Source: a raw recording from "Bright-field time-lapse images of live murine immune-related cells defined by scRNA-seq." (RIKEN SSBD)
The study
The depositors filmed single live mouse cells in bright field, then isolated each with an automated cell picker and profiled it by single-cell RNA sequencing, which gave its type. One set covers three cell lines (T cell, leukemia, hematopoietic progenitor); the other covers primary CD4+ T, CD8+ T and B cells from blood.

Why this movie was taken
It is one of many recordings in a collection pairing label-free movies with sequencing-defined cell types, and was not chosen for a particular event. It shows one cell assigned to the leukemia line, from the three-line set, apparently imaged as a mixture (inferred from the file name). Greyscale transmitted light, one focal plane, Nikon Ti2-E, 20x objective; there is no fluorescent marker, and brightness is optical contrast that depends on focus. 30 frames, 1 min apart, 0 to 29 min. The field is 32 x 32 µm, enlarged 4x from 100 x 100 px (0.08 µm per pixel as shown), with fixed contrast and no frame averaging. The crop appears re-centred on the cell in each frame, so travel cannot be read. No treatment is recorded; medium, temperature and substrate are unknown.

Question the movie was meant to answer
What do the shape, outline and internal texture of this cell look like in bright field, and do they change over 29 min?

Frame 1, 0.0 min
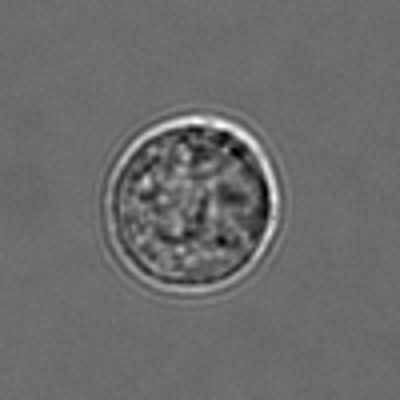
This mouse leukemia-line cell is resting in a nearly round form, very slightly oval at about 13.2 by 13.9 µm, the shape expected of a non-adherent blood cell when cortical tension outweighs adhesion and protrusion. Beneath its plasma membrane, a cell of this kind carries a thin actomyosin cortex. That cortex resists internal pressure and rounds the cell up; in T cells, reducing its F-actin lowers cortical tension and brings on blebs (PMC7028084). None shows here, nor any ruffle: the edge is smooth and continuous, which suggests an intact membrane and a fairly evenly tensed cortex.

The interior is crowded with fine grains and short dark and bright patches, produced by refractive-index differences among organelles such as mitochondria, vesicles and perhaps lipid droplets, along with nuclear chromatin. In leukemic blasts the nucleus usually fills much of the cell, but I cannot trace a nuclear envelope in this single plane. The dark curved segments near the centre could be nuclear folds, nucleoli or overlying organelles. Rounding could also mean mitosis, yet no metaphase plate or furrow is evident, so interphase is more likely though unproven.

The recording asks whether this label-free shape and texture hold steady over 29 min. A living cell should keep rearranging its contents even if its outline stays round; one frame cannot show that.

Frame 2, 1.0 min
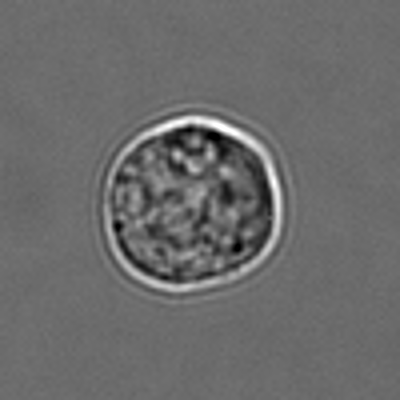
The cell is no longer at rest as a sphere: within one minute its cortex has become uneven, drawing the outline into a rounded polygon with a blunt corner at one pole and flatter stretches beside it and on the opposite side. The overall width barely changes, so this is a redistribution of surface rather than clear swelling or shrinkage. Probably actomyosin tension has risen in some cortical patches, or relaxed or gained new actin in others; a soft corner without a detached clear bulge fits gentle cortical remodelling better than a bleb.

The contents have moved too. A cluster of bright granules, probably vesicles or lipid droplets, now sits beneath the corner, either carried there or brought into focus as the cell deformed. The dark central bar, its neighbouring patch and a compact spot near the edge are still recognisable, so the cell has not simply rolled over. The more persistent central texture could be nuclear, but no envelope confirms that.

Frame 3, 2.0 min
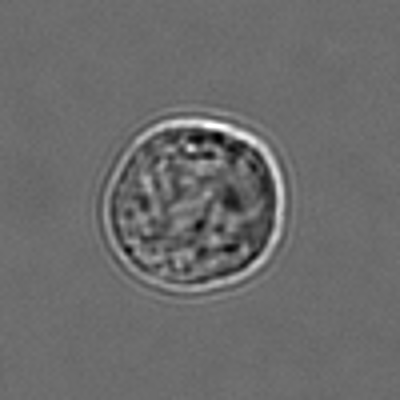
The cortex has eased the blunt corner back into a broad curve within a minute, so that deformation was transient and did not grow into a protrusion. The cell is not yet round: it stays slightly oval, about 13.3 by 14.2 µm, with a flatter stretch beside the former corner and others on the flanks. Probably local actomyosin tension has only partly evened out.

The contents have turned as well as shifted. The inner and outer texture both match the previous minute best after a turn of about 10°, which carries the large dark patch roughly 0.7 µm in the same sense, so a small roll of the cell or a swirl of its cytoplasm is likely. Beneath the former corner, the cluster of bright granules has given way to one bright granule among short dark bodies; vesicles or droplets may have dispersed, or merely left the focal plane. On the opposite flank, elongated streaks now appear, a shape that would suit mitochondria, though nothing here identifies them. A dark spot against the membrane lies about 2 µm farther along the edge, opposite to the general turn, so if it is the same body, peripheral organelles also move on their own.

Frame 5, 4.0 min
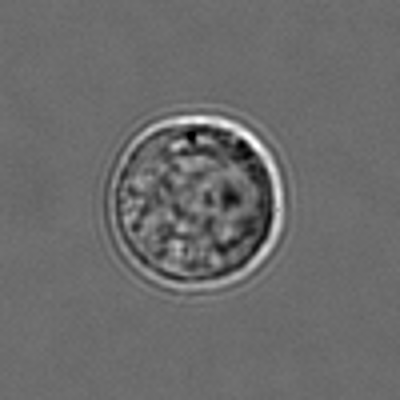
The cell has finished rounding up: its longer axis shortened by about half a micrometre, mostly in the first minute, and the flattened flank filled out, leaving an almost perfect circle about 13.5 µm across. Cortical tension has probably become even again. With no bleb or ruffle following, the earlier corner looks like a brief fluctuation rather than the start of polarisation or migration.

Inside, the large dark patch holds its place within about half a micrometre through all three minutes, and between 2 and 3 min the central texture as a whole stays closely matched, so the interior is briefly steady; the patch could be a nucleolus or dense chromatin. A cap of dark bodies also persists under the former corner, bounded on its inner side by a curved dark line that might be the nuclear edge, with organelles packed between it and the membrane. Elsewhere, organelles turn over faster: the streaks vanish, and two bright granules, perhaps lipid droplets or vesicles, appear near the opposite flank at 3 min and are gone by 4 min. A small focus shift could explain some of these losses.

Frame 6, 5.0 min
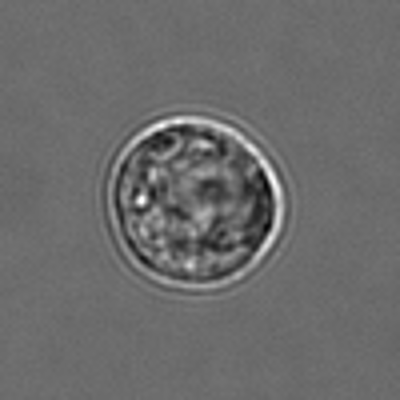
The cortex has deformed again: within a minute, the membrane that lay over much of the dark cap has flattened, and a blunt corner has formed next to it. Width stays between 13 and 14 µm, so the cell is redistributing its surface rather than swelling. A second corner within five minutes suggests recurrent, uneven cortical activity, probably local actomyosin contraction or actin assembly. With no clear bulge separating from the cell body, blebbing is less likely.

The contents shift with it. The dark cap gives way to a dark crescent beneath the new corner; its organelles may have slid along the cortex, or different material may have come into focus. The large dark patch moves about 1.5 µm toward the centre and fades, so the interior's steadiness was brief. A simple in-plane turn does not bring the texture as a whole back into register, so the contents mixed, tilted or passed through focus. On the opposite side, a bright granule and a dark oval body with a bright rim appear, perhaps a droplet and a vacuole, though refocusing could reveal both.

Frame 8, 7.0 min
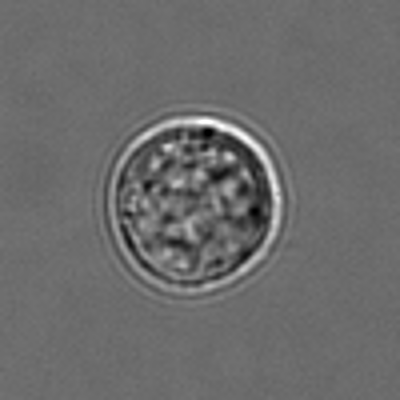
The cortex has relaxed its second corner: the bend is still present at 6 min, with the flank on one side filling out, and by 7 min the cell is nearly round again, 13 to 14 µm across, with only a slight flattening beside the former corner. Probably a local imbalance in actomyosin tension evened out. This corner lasted at least a minute without growing, so it still shows no sign of a sustained protrusion or migration.

The dark crescent stays beneath the corner at 6 min and is gone at 7 min, leaving compact dark spots near the membrane. That timing links it to the deformation: organelles may have packed there and then dispersed, though sharper surface curvature could itself darken the region. The bright granule opposite persists to 6 min, then disappears as an even mosaic of rounded grains and short dark bodies replaces the curved bands. The grain size itself hardly changes. So broad a change could mean mixing of organelles, but a roll or small focus shift could explain it too, and a roll could also hide the corner.

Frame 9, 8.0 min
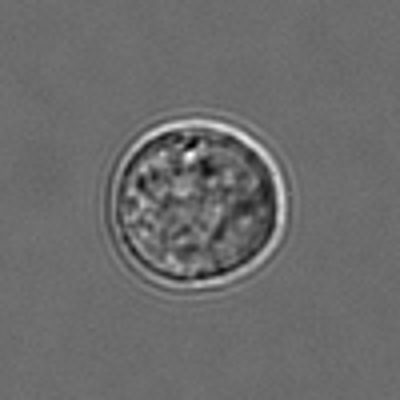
The contents turn while the cortex becomes uneven for a third time. Within a minute, the inner and peripheral organelles swing round together by roughly 15 to 20°, carrying a dark body near one pole and a deeper dark patch 1 to 1.5 µm the same way; only with that turn does the texture match the previous minute. The cell has probably rolled about its viewing axis, or its cytoplasm has swirled beneath the cortex.

Meanwhile the cell bulges into a broad, blunt shoulder between two flattened flanks. The axis through the shoulder barely lengthens, while the perpendicular axis shortens by about half a micrometre, so the cell is reshaping without obvious swelling. Unequal actomyosin tension, squeezing some flanks while a softer sector rounds outward, is a likely cause. The contour stays continuous, with no separated bleb.

Beneath the shoulder, the cytoplasm now looks smoother, and a dark streak and a diffuse dark patch lie along the inner side of this zone; coarse granules remain on the opposite side. Organelles may have been displaced, or this sector may have moved out of focus. A bright granule, perhaps a droplet, appears beside the dark body near the pole.

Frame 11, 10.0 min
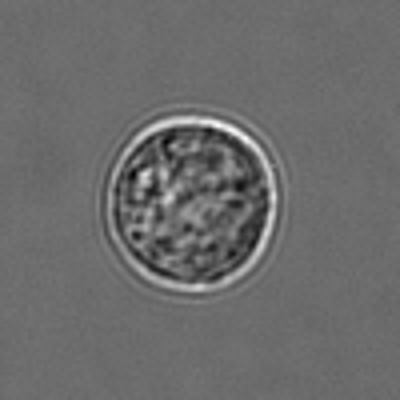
The cell takes its broad shoulder back in and passes through a faceted shape before rounding up. At 9 min the shoulder is gone and the membrane beside it has flattened, while other flanks meet at blunt corners near the adjoining pole; by 10 min these have largely filled out. The slightly longer axis now lies roughly across the former shoulder axis, with both still about 13 to 13.5 µm. Uneven actomyosin tension probably shifted around the cortex, though rolling of an already uneven cell could contribute.

The contents swing back by about 10° by 9 min, opposite to the previous turn, so the cell or its cytoplasm is rocking rather than rotating steadily. The deeper dark patch survives to 9 min, then fades or can no longer be matched. A dark band also appears inside another flank at 9 min and disperses or leaves focus by 10 min, when a smoother pale region lies near the centre, ringed by darker bodies. That could be nucleus with organelles around it, but no envelope is traceable. Bright granules still lie near one flank at 10 min, but none can be matched securely, and the texture as a whole no longer resembles that at 9 min.

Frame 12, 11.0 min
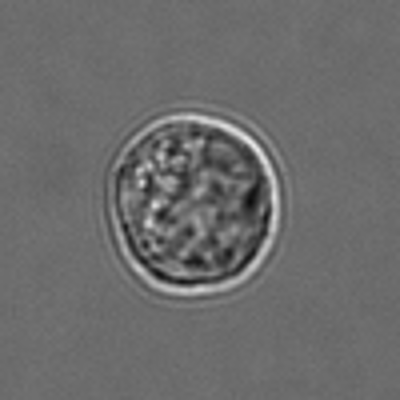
The cortex has become uneven again, one minute after the cell had nearly rounded up. A blunt corner now separates two flattened stretches on the granule-rich side, and the adjoining pole has flattened into a broad base between two soft bends, while the flank opposite the granules stays smoothly curved. The long axis gains about half a micrometre and the short axis hardly changes, so this is still mainly reshaping. Local actomyosin tension probably pulled these stretches flat, and no bleb or protrusion forms at the corners.

Inside the corner, the two or three coarse bright patches give way to about half a dozen small bright granules in a loose arc. Vesicles or lipid droplets may have spread apart, or a focus shift may have resolved a cluster already there. A small dark body nearby seems to move about 1 µm inward, yet a central dark spot and another near the far pole barely move, so simple in-plane rotation is unlikely. Near the flank opposite the granules, two dark bodies are replaced by one elongated patch, perhaps organelles gathering or overlapping. The granules' one-sided grouping could reflect an off-centre nucleus, but its edge remains untraceable.

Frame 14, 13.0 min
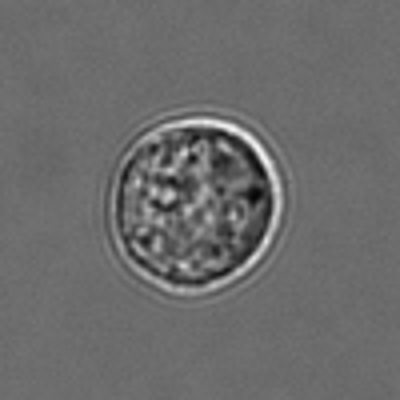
The cortex has let the corner on the granule-rich side relax: by 12 min the cell is almost circular, just under 14 µm across. By 13 min it is slightly uneven again, with two flatter stretches meeting at a blunt bend near the adjoining pole. This continues the brief cycles of deformation and recovery, probably driven by shifting actomyosin tension, and no bleb or lasting protrusion forms.

The dark patch beneath the opposite flank condenses from an elongated shape into a compact body at 12 min and stays within about half a micrometre to 13 min. Its persistence favours gathered organelles or one dense inclusion over a chance overlap, and argues against a large roll of the cell. Meanwhile, the arc of bright granules is replaced first by bright grains beside a dark streak near the membrane, then by a bright patch bordered by dark bodies deeper inside. Vesicles or droplets may be regrouping there, although a small focus shift could also produce this sequence.

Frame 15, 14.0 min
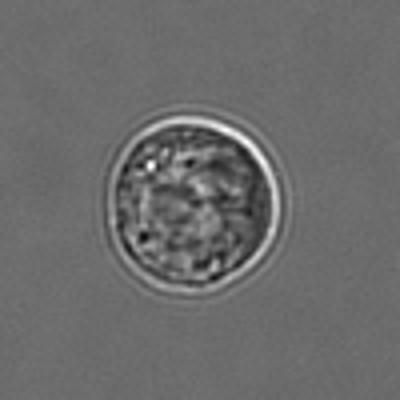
The cortex has partly evened out again: the flatter stretch on the granule-rich side of the bend has filled into a curve, while the stretch on the other side stays slightly flat. Width holds near 13.5 to 14 µm, consistent with shifting actomyosin tension rather than a volume change.

The interior changes more than the surface. The compact dark body beneath the opposite flank is gone, leaving only thin dark streaks, so a loose organelle cluster that dispersed now seems as plausible as a single dense inclusion; it may also have left the focal plane. The bright patch bordered by dark bodies disappears too, and one very bright granule, perhaps a lipid droplet, appears nearer the membrane. Two small dark spots stay within about half a micrometre, arguing against a large roll. Between them, a smoother, faintly mottled region has replaced coarse grains. It might be nucleus newly in focus, but no complete envelope is visible, and a small focus shift could explain much of this.

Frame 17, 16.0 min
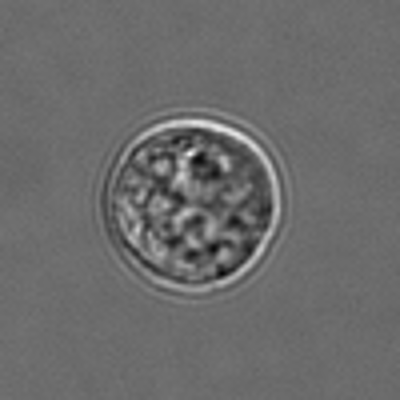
The contents change more than the surface: the fine grains that fill the cell at 15 min give way by 16 min to a coarser mosaic of dark bodies and curved bright bands. Organelles may be gathering into larger groups, but the edge contrast on the former granule side also nearly vanishes at 16 min, so a tilt or small focus shift is the likelier cause. One dark patch beneath the broad pole, present at 15 min, stays within about 1 µm and becomes larger and darker, so part of the arrangement persists. The very bright granule is lost by 15 min, suggesting movement out of focus more than a droplet dissolving. The smooth region I tentatively called nucleus also breaks into coarse texture, weakening that reading.

The cortex keeps making small adjustments. One flattened flank rounds out by 15 min while another, on the former granule side, straightens; by 16 min, mild flattening returns on both sides of the opposite pole. Width stays near 13.5 µm, with no bleb or sustained protrusion, consistent with shifting actomyosin tension.

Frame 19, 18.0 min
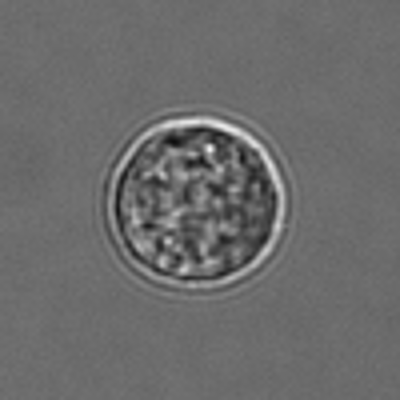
The coarse mosaic of dark bodies lasts no more than a minute: finer grains fill most of the cell by 17 min and remain at 18 min. That makes any organelle gathering at most a brief clustering, with a roll or focus shift more likely. The large dark patch beneath the broad pole is already lost at 17 min, when two compact dark bodies sit together on the former granule side; they too cannot be matched by 18 min. A very bright granule, perhaps a lipid droplet, then lies near the broad pole, but nothing shows it is the earlier one.

The cortex meanwhile draws the opposite pole into a blunt corner at 17 min, then flattens it by 18 min as a flank beside the broad pole becomes faceted. The axis between the poles shortens by roughly 0.2 µm while the cross axis stays near 13.7 µm. Shifting actomyosin tension remains the likely cause, with no bleb or lasting protrusion.

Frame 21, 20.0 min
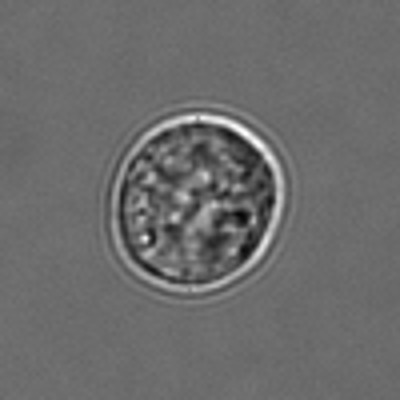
The cortex first rounds the cell up, then draws it out along a new axis: at 19 min the cell is nearly round, and by 20 min the axis running roughly through a blunt corner has lengthened by about 0.6 µm while the cross axis has shortened by about as much. Two flanks have flattened on either side of that corner, and the opposite side stays curved. This is again reshaping without clear swelling, probably from uneven actomyosin tension, though a roll of an uneven cell would look similar. No bleb or protrusion forms.

Organelles on the cornered side form a group of bright patches and dark bodies at 19 min. One of those dark bodies probably persists, larger and darker and within about 1 µm, at 20 min. The bright patches cannot be matched securely; three granules farther inward may be the same ones displaced, or new ones in focus. The bright granule near the broad pole is lost by 19 min, and another, perhaps a lipid droplet, lies near the opposite flank at 20 min. Partial persistence argues against complete mixing.

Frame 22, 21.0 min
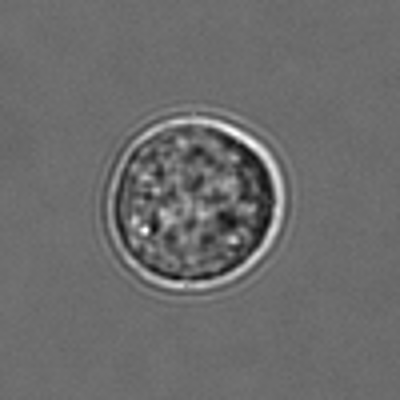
The cortex partly undoes the last elongation within a minute: the long axis shortens by about 0.3 µm while the short axis regains as much, so the cell is again almost round, about 13.2 by 13.8 µm. The blunt corner softens as the flank on one side of it fills out, but the other flank stays slightly flat. Uneven actomyosin tension probably relaxed only in part, and no bleb or protrusion follows.

Two structures persist inside. The very bright granule, perhaps a lipid droplet, keeps its dark neighbour and shifts about 0.7 µm along its flank; the dark body on the cornered side probably moves about 1 µm inward. Lying on opposite sides of the cell and moving in opposite directions, they fit a small turn, but the rest of the texture allows only a degree or two, so local organelle movement or deformation must add to it. The three inner granules can no longer be matched, and a mottled mosaic replaces the pale central patch, through mixing or refocusing. The darker margin beneath the flat flank has lain on this side throughout, inside a brighter stretch of edge, so uneven light or a lasting tilt explains it more readily than newly granule-poor cytoplasm.

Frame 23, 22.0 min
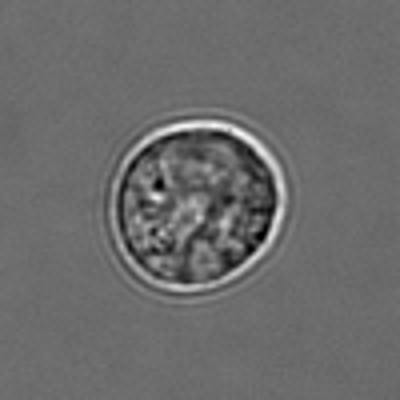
The cortex pulls the blunt corner sharper again: the flank that had rounded out by 21 min flattens within a minute, while the flank on the other side stays slightly flat. Width remains near 14 µm. A corner returning between the same two flanks suggests that uneven actomyosin tension can recur in one cortical region, though a small roll could re-expose it. No bleb or protrusion forms.

Two very dark bodies now lie against the membrane beneath the newly flattened flank, perhaps organelles pressed there or newly in focus; neither can be matched securely to the earlier dark body. On the opposite side, a bright granule with a dark neighbour sits about 3 µm along the flank from the previous pair, with the pair's orientation turned. It may be the same droplet moved, or a different one.

Toward one pole, a smoother region is partly bounded by a thin curved line. This could be nuclear edge, but the line does not close, and refocusing could produce it.

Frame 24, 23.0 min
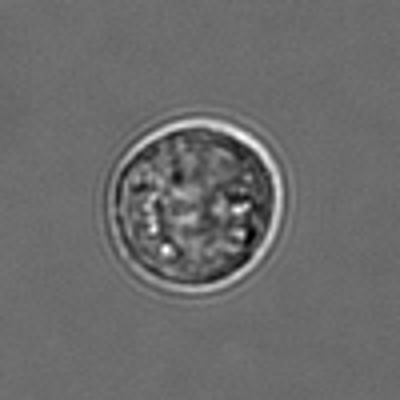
The cortex lets the blunt corner round out again within a minute: the newly flattened flank fills into a curve, while the flank on its other side stays slightly flat. The cell is close to circular, about 13 by 13.7 µm, so uneven actomyosin tension probably relaxed without a clear volume change. No bleb or protrusion follows.

As that flank fills out, one of the very dark bodies pressed beneath it probably remains, now only about half a micrometre farther from the membrane, beside a bright patch. So small a retreat fits organelles being released from a squeezed margin, but the rest of the texture cannot be matched to the minute before at any turn up to 30°, so a tilt or focus change may have brought a different body into view. Another bright granule with a dark cap appears nearby. On the opposite side, the droplet-like pair breaks up or leaves focus, and a short row of bright granules and one very bright round granule appear several micrometres along the flank, too far to match confidently.

The smoother region toward the pole partly persists, but its curved line is lost, weakening my nuclear-edge reading.

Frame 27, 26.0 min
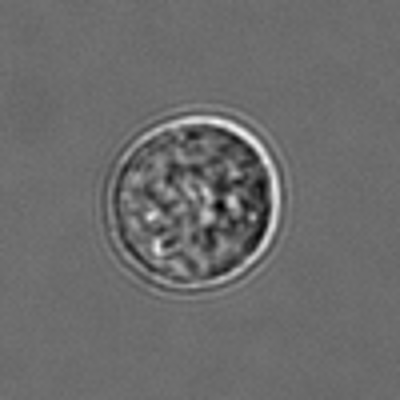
The cortex goes through another brief cycle: by 24 min the membrane has flattened along two opposing flanks, leaving a blunt corner at the pole between them, and by 25 min the cell has rounded up again and stays nearly circular to 26 min. The cell is about 12.9 by 14.2 µm when flattened and 13 by 13.7 µm afterwards, so uneven actomyosin tension that soon relaxes still fits better than swelling, though a roll of an uneven cell could contribute. No bleb or protrusion forms.

A dark body still lies beneath the flattened flank at 24 min, but about 1.5 µm along the membrane from the earlier one and hardly nearer to it, so squeezing outward is not shown and it may be a different organelle. By 25 min it can no longer be matched, and a very bright granule with a dark cap, perhaps a lipid droplet, appears deeper inside for only that frame. At 26 min an even mosaic fills the cell, with smaller bright granules. Such one-minute appearances suggest movement through the focal plane more than droplets forming or dissolving. The nucleus remains untraceable.

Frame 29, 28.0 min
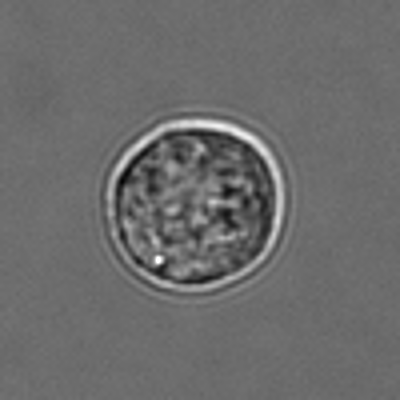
The cortex has become faceted again. By 27 min the membrane flattens along two opposing flanks, with blunt bends at their ends. By 28 min the flank on the granule-poor side of that pair rounds partly out, while the other straightens further between two distinct corners. Width stays near 13.5 to 14 µm, so uneven actomyosin tension probably reshapes the surface without clear swelling. No bleb or protrusion forms.

Two very bright round granules, perhaps lipid droplets, lie about 2 µm apart at 27 min, close to where an elongated bright granule lay at 26 min. One remains at 28 min, nearer the membrane with a dark body beneath it; it could be either of the two, since both were about 1.5 µm away. Dark bodies on the opposite side probably persist, which argues against a large roll.

A smoother central region, partly ringed by darker bodies, appears at 27 min and regains coarse texture by 28 min. It could be nucleus passing through focus, but no envelope confirms it.

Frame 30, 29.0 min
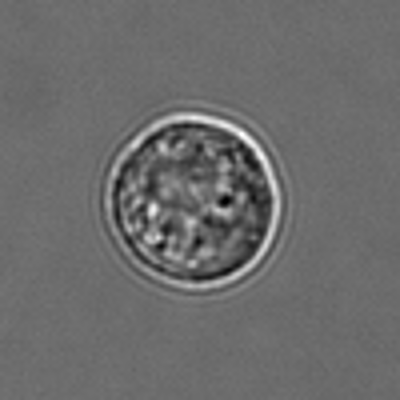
The cortex is rounding the cell up once more: the two distinct corners soften and the straight flank between them partly fills out, leaving an almost circular cell about 13.4 µm across. Uneven actomyosin tension has probably relaxed, with no bleb or protrusion.

The inner contents seem to have turned by about 25° within the minute, while the outer zone shows no matching turn, as if the interior swung beneath the cortex or the cell rolled and tilted. Where two dark bodies lay on the far side, one compact, very dark body now sits between their former positions; that turn would carry one of them there, though merging or overlap remains possible. The very bright granule is gone; a more diffuse bright patch with a dark body beneath it lies about 1.5 µm farther inward, perhaps the same droplet and neighbour displaced and defocused. A smoother central region returns, surrounded by coarser granules, so an underlying nucleus remains plausible, though no envelope is traceable.

Over 29 min, then, this cell keeps its size within about 2% in diameter and its near-round form, while its outline fluctuates and its texture changes from minute to minute, without visible division or sustained polarisation. One-minute sampling in one plane cannot fully separate organelle movement from rolling or refocusing.

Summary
This leukemia-line cell behaves as a tensed, rounded, non-adherent cell: an actomyosin cortex, known from similar cells but not labelled here, probably holds it near circular while organelles move beneath. It starts nearly circular at 0 min, then repeatedly facets and recovers. Blunt corners or flattened flanks appear at 1, 5, 8, 11, 17, 20, 22, 24 and 27 min, and the outline is close to round at 4, 7, 10, 12, 19, 25 and 29 min. Mean diameter holds at 13.3 to 13.7 µm, with the longest axis at most about 10% longer than the shortest, so the surface reshapes without clear swelling. No bleb, sustained protrusion, furrow or division appears.

Inside, granules and dark bodies rearrange between minutes. Some last two or three frames, such as the dark patch at 2 to 4 min and the compact body at 11 to 13 min; others last one. In a few intervals the contents turn as a group: about 10° by 2 min, 15 to 20° by 8 min and back about 10° by 9 min, and probably the inner part by about 25° at 29 min. By about 3 min, texture resemblance has fallen to chance. Uneven cortical tension, organelle transport and partial rolling are likely causes; small focus or tilt changes could contribute, as at 16 min when one edge nearly fades out.

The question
The movie answers this partly. It clearly shows appearance: a near-circular cell with a smooth, continuous outline and a crowded, granular interior. It also shows that size and overall form persist while the outline changes subtly, as in the corners at 1, 20 and 24 min compared with the rounder outlines at 4, 12 and 29 min. Texture clearly changes in arrangement, less in grain size: the even mosaic at 7 min, the single very bright granule at 14 min and the compact dark body at 29 min differ markedly. What causes this is not resolved, because one plane sampled each minute cannot separate organelle movement from rolling or refocusing. One cell also cannot define the leukemia line: three other cells assigned to it in this collection put out ruffles, thin projections or a knob-like tail that could be a uropod, and two are strongly elongated, so this one is an unusually round, quiet example.

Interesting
1. The cortex deforms and recovers within one to three minutes, several times on the same side (5, 8, 20 and 22 min are candidates), but also on the opposite side (11 min) and at a pole (24 min). This could reflect pulsed actomyosin contraction. I am moderately sure of the shape changes, but not of their cause, nor that one patch of cortex recurs, since the contents sometimes turn. Imaging labelled myosin and F-actin every few seconds, with and without a myosin inhibitor, would test it.

2. Bright granules often gather on one side, clearly at 14, 21 and 29 min. An off-centre nucleus or organelle polarity could explain this, but confidence is low: the opposite margin is darker, inside a brighter edge, in every frame, even when the contents turn, so uneven light or a lasting tilt probably makes much of the asymmetry. DNA, centrosome and lipid-droplet dyes imaged in z-stacks would test it.

3. The interior loses its recognisable pattern within about three minutes, while the cell keeps its size. Active, ATP-dependent stirring is plausible: in Jurkat T cells, depleting ATP slows intracellular vesicles (PMC7514293). The bright edge keeps much the same width throughout, which argues against large focus drift, but rolling and small shifts remain, so confidence is low to moderate. Fast z-stacks of a gently immobilised cell, before and after microtubule disruption or ATP depletion, would separate them.

